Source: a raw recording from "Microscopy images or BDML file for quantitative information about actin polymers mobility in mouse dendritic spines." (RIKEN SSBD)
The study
The authors image cultured mouse hippocampal neurons before and after glutamate uncaging, a protocol for inducing structural long-term potentiation of dendritic spines, and ask how actin filaments affect the movement of large molecules inside spines. Neurons express soluble fills or EGFP-tagged proteins; some carry ADF/cofilin or control shRNA.

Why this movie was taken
It is one short example series from that collection, here for cofilin, an actin-binding protein. The neuron (12-15 days in vitro) expresses cofilin-EGFP and mCherry. Left: cofilin-EGFP; middle: mCherry cell fill; right: merge (EGFP green, mCherry magenta); channel identity is inferred. Frames appear to be maximum projections. Each panel is 17.7 µm wide (0.046 µm per pixel). Uncaging was at time 0; the target spine is not marked and the pulse settings are unknown. There are 6 unevenly spaced frames; the archive lists only -10, +1, +15 and +30 min, so exact frame times are unknown. Frames 1-3 are inferred to precede uncaging, with frame 4 at about +1 min. Black edges are probably drift-correction padding. Contrast is fixed per channel, without bleach correction; bright areas may be saturated. EGFP frames 4 and 5 are labelled 'repair', meaning unknown.
Question the movie was meant to answer (inferred): do the shape of spines and the distribution of cofilin-EGFP relative to the cell fill change after glutamate uncaging, and if so where and for how long?

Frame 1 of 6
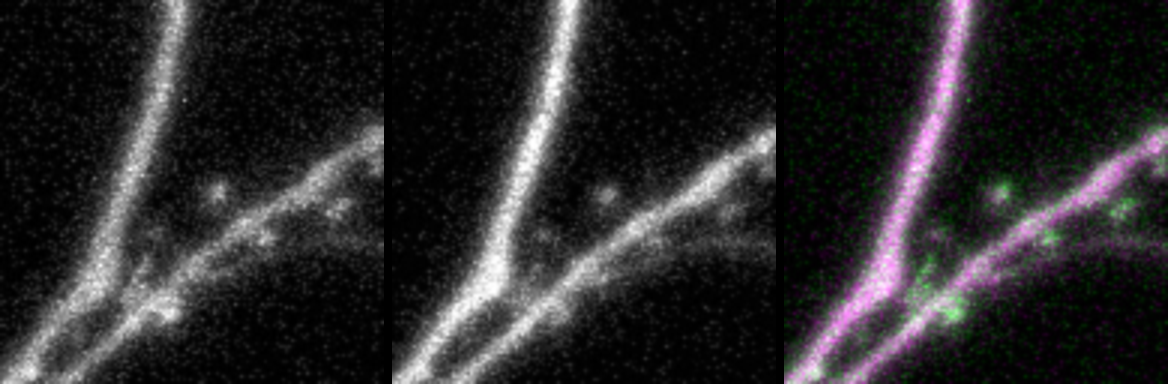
These hippocampal dendrites carry spines, micron-scale protrusions that receive most excitatory synapses and are held in shape by a continually turning-over actin network. Cofilin binds actin filaments, severs them and promotes their disassembly, which supplies monomer for new growth; in other work, phosphorylation by LIM kinase blocks its binding and slingshot phosphatase restores it. Glutamate uncaging will activate receptors on a chosen spine. In other studies the resulting NMDA-receptor calcium entry enlarges the head within minutes, while cofilin is drawn in and retained there with actin. The mCherry fill reports accessible cell volume, so cofilin-EGFP exceeding it suggests binding rather than simply a larger compartment.

The neuron is presumably still unstimulated here. One dendrite is thick and nearly spine-free, while the thinner one beside it bears several protrusions, including a head roughly 1 µm across standing off the shaft between the two, its neck too thin or dim to resolve. Cofilin already favours spines: the shafts are dominated by fill, whereas this head and several along the thinner dendrite are relatively cofilin-rich, probably because spines hold more filamentous actin. Within the isolated head, cofilin appears skewed toward one side, perhaps an actin subdomain, though a small channel offset could mimic this.

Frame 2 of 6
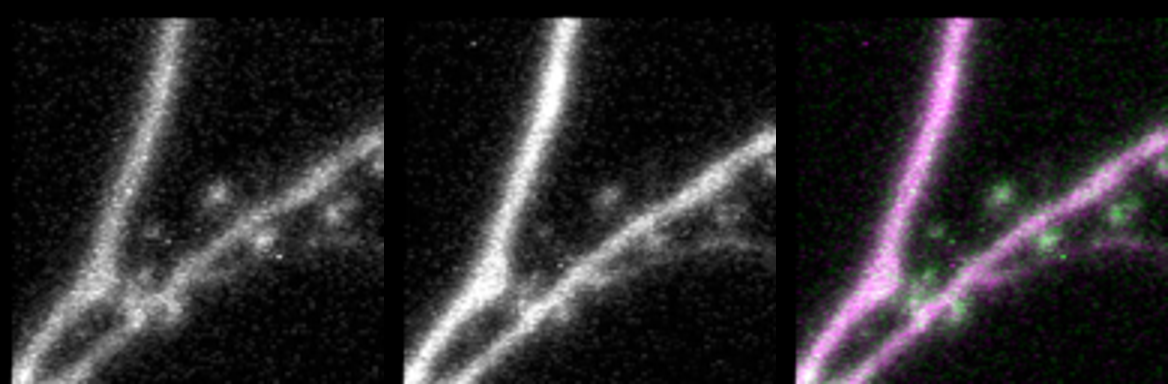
The spines keep their cofilin enrichment through what is presumably still the baseline, as expected if cofilin is continually exchanging on a standing pool of spine actin. The isolated head stays in place at about the same size and remains cofilin-rich relative to fill. Its cofilin now covers more of the head, so the skew noted earlier is not a firm sign of a fixed actin subdomain.

Other spines fluctuate modestly. A head beneath the thinner dendrite and one farther along it look more compact and cofilin-rich, and a small, faint head beside the thick dendrite is easier to see. Near where the two dendrites converge, the cofilin-rich protrusions have changed their arrangement. Unstimulated spines in other work remodel in this way through actin turnover, but focus or a different projection could contribute. The shafts remain fill-dominated, with no sign of coordinated spine enlargement. Any response to uncaging must exceed this spontaneous variation.

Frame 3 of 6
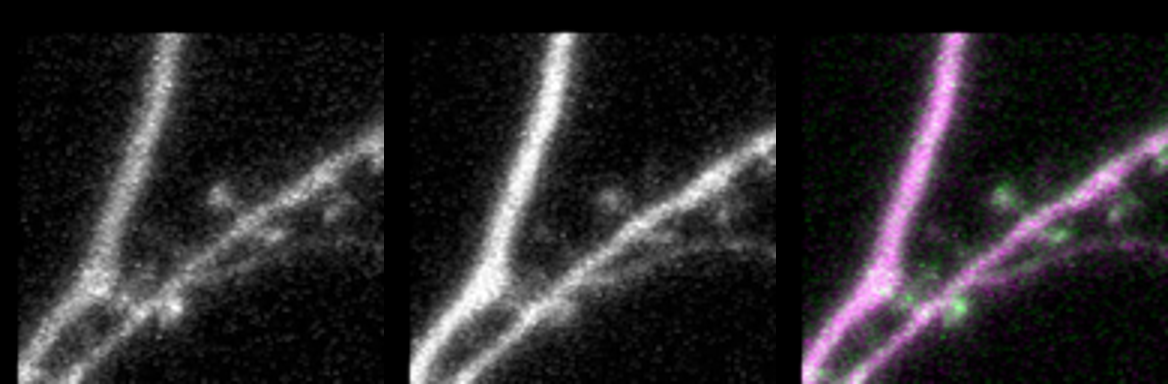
Before the presumed uncaging, spine cofilin keeps fluctuating, but not wholly independently: several heads dim together while one brightens. The head beneath the thinner dendrite, across the shaft from the isolated head, loses about half of its cofilin signal above its surroundings and part of its fill. The more distant head on that dendrite also dims in cofilin with little change in fill, and the small head beside the thick dendrite has almost disappeared from the cofilin signal. The protrusion near the convergence instead regains a compact, brighter cofilin patch without a matching rise in fill, which suggests local binding or redistribution rather than swelling. Local actin turnover could produce these changes, but several heads moving the same way also fits a small change of focus.

The isolated head is the steadiest: its cofilin and fill have stayed within about 10% of their mean through all three frames, and it remains cofilin-enriched. A faint bridge now runs from it toward the thinner dendrite, so that is probably its parent shaft, although the neck is barely resolved. Single heads can therefore swing up to twofold in cofilin without a stimulus, and a convincing response should be localized, exceed this and persist.

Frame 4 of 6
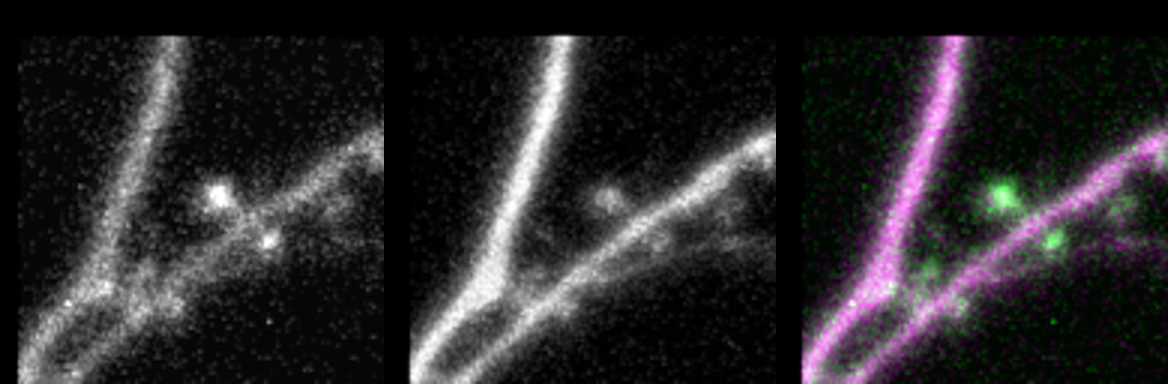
The isolated head abruptly swells and fills with cofilin, the first change that clearly exceeds the baseline fluctuations and fits the presumed first minute after uncaging. Its fill, which tracks head volume, nearly doubles to about 1.9 times baseline, while cofilin rises to at least 2.8 times with its brightest part saturated, so recruitment or retention outpaces a real enlargement. The neck toward the parent dendrite also becomes distinct, especially in cofilin. This joint rise makes the head the most plausible target, and the fill channel carries no "repair" label. In other work, uncaging on one spine draws in cofilin with actin within 5 minutes as the head enlarges (PMC7688896). Whether it arrives active is disputed: one uncaging study argues that phosphorylated cofilin accumulates and supports growth (PMC5011767). Neither phosphorylation nor actin is imaged here.

A smaller head across the parent dendrite, roughly 3 µm away, also gains compact cofilin, about 1.5 times its highest baseline level, while its fill stays near the top of its baseline range. It could be a second target, a neighbour reached by glutamate or signalling, or coincidental remodelling. The response is not general: the patch near the convergence loses brightness, much as it did during baseline. Cofilin also dims slightly along both shafts, including far from the two heads, so bleaching, focus or the unexplained "repair" is likelier than local depletion of a donor pool.

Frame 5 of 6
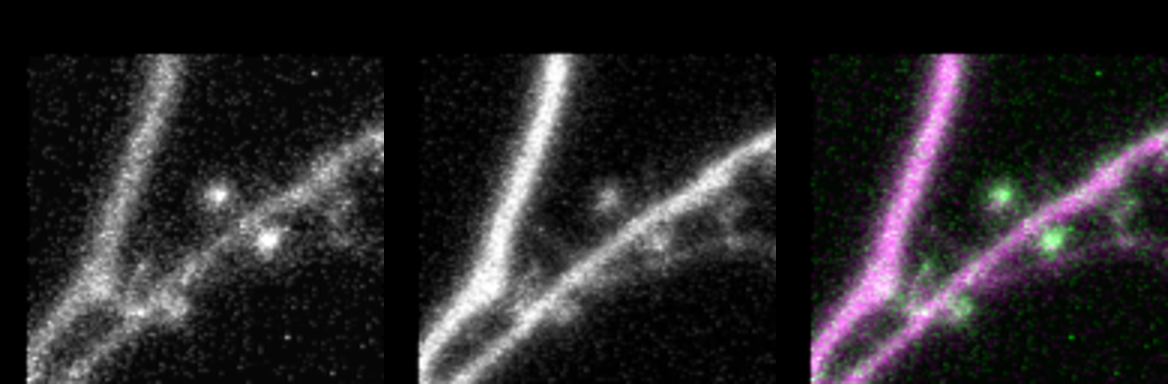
The two cofilin-rich heads now diverge: the isolated one partly relaxes while the one across the parent dendrite enlarges. If this frame is about +15 min, as the archive's listed times suggest, the isolated head has given back part of its swelling but keeps about 1.5 times its baseline fill. Its cofilin falls further, to about 1.75 times baseline, so most of the excess of cofilin over fill has gone. Some cofilin has therefore probably unbound and left through the neck as the initial swelling subsided, though a focus shift could contribute. A large early swelling that settles to a smaller gain is typical of structural potentiation in other work.

The head across the parent dendrite gains cofilin again and its patch is now the broadest and strongest in the field. Its fill rises too, by roughly 60% since the last frame, so it is swelling as well as holding cofilin; saturation hides how much cofilin it gained. Its growth lags that of the isolated head, which favours delayed recruitment of a neighbour or a separate remodelling event, although a second target remains possible. In single-spine uncaging elsewhere, unenlarged neighbours did not accumulate cofilin (PMC5011767). Opposite changes in the two heads argue against bleaching alone. Shaft cofilin hardly falls further, giving no support for local donor-pool depletion.

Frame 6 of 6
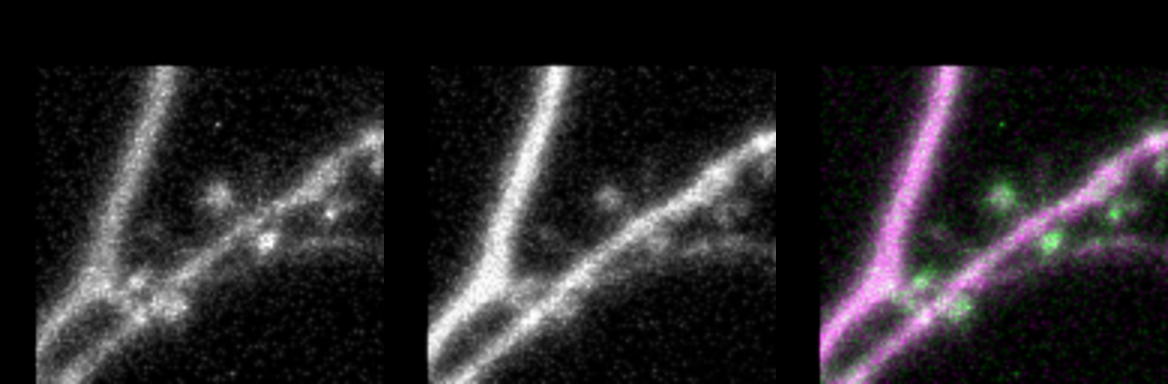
Both heads lose signal at what is probably about +30 min, but neither has returned to its baseline average. The isolated head falls in cofilin and fill together: its patch is dimmer and more diffuse, its fill is about 1.25 times baseline and its cofilin about 1.45 times. Because the cofilin-to-fill ratio barely changes from the previous frame, loss of volume explains this drop better than further unbinding, and the head keeps a small residual enlargement and a slight cofilin excess. The head across the parent dendrite stays strongly cofilin-rich, still above its highest baseline level, while its fill shrinks back close to the top of its baseline range. It therefore retains cofilin longer than it retains added volume, probably on its actin network.

Other spines regain compact cofilin. The one farther along the thinner dendrite does so with its fill unchanged, returning to about its highest baseline level, while one near the convergence rises in fill as well. The curved neurite also brightens in both signals, so refocusing probably explains part of this. A small remaining gain in the isolated head is compatible with weak structural potentiation, but with the target unmarked and this much variation among spines, one frame cannot establish it.

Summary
Spine heads hold a dense, turning-over actin network. Cofilin binds and severs its filaments, so cofilin-EGFP exceeding the mCherry fill suggests local binding or retention rather than extra volume. In the presumed baseline (frames 1-3), spines were already cofilin-rich relative to the shafts; several heads swung up to twofold in cofilin, but the isolated head was steady. At about +1 min (frame 4, inferred), the isolated head nearly doubled its fill and gained at least 2.8 times its cofilin, and its neck became distinct. A smaller head roughly 3 µm away across the thinner dendrite gained cofilin with little change in fill. By probably +15 min (frame 5), the isolated head had partly relaxed, to about 1.5 times its baseline fill, with most of its cofilin excess gone, while the opposite head had gained both cofilin and fill. By probably +30 min (frame 6), the isolated head kept about 1.25 times its fill and 1.45 times its cofilin, and the opposite head stayed cofilin-rich as its fill fell back. In other work, wild-type cofilin accumulates in a stimulated spine for 30 min as it enlarges (PMC5011767); how phosphorylation governs this is debated, and neither calcium, phosphorylation nor actin was imaged here.

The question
Largely answered for this one example. Both shape and cofilin distribution change: frame 4 against frames 1-3 shows enlargement of the isolated head and cofilin enrichment beyond the fill in two heads. Frames 5 and 6 show the isolated head shrinking toward, but not reaching, its baseline, and losing most of its cofilin excess by about +15 min. Enrichment persists in the opposite head to the last frame, while its enlargement is late (frame 5) and mostly reversed by frame 6. The sudden joint rise makes the isolated head the likeliest target. The fill change does not depend on the "repair" of EGFP frames 4 and 5, but the size of the cofilin change could, and saturation hides its peak. The unmarked target, uncertain times, possible refocusing and absence of an unstimulated control prevent firm attribution to uncaging, and one series cannot show how typical this is.

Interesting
1. Two heads on opposite sides of one dendrite gain cofilin together, but the isolated one swells at once and the other only in the next frame (frames 4-5). This could mean a target and a neighbour reached by glutamate or diffusing signals. Confidence: moderate for the divergence, low for the cause. Test: uncage at one marked spine with calcium imaging, varying its distance from the neighbour.

2. In the isolated head, most of the excess of cofilin over fill is gone by frame 5, whereas part of the enlargement lasts to frame 6; the opposite head instead keeps its cofilin as its volume falls. Cofilin retention and head volume may therefore be controlled separately. Confidence: moderate for the isolated head, low for the contrast because of saturation and "repair". Test: image F-actin and volume together across uncaging doses, using non-binding and phosphomimetic cofilin.

3. Cofilin near the convergence dims as the two heads brighten (frame 4) and is more compact again by frame 6. Spines might compete for cofilin, but a similar dip occurred in frame 2, before the presumed uncaging, so spontaneous turnover or refocusing is likelier. Confidence: low. Test: raw z-stacks, mock uncaging, and photoactivatable cofilin to follow exchange between spines.

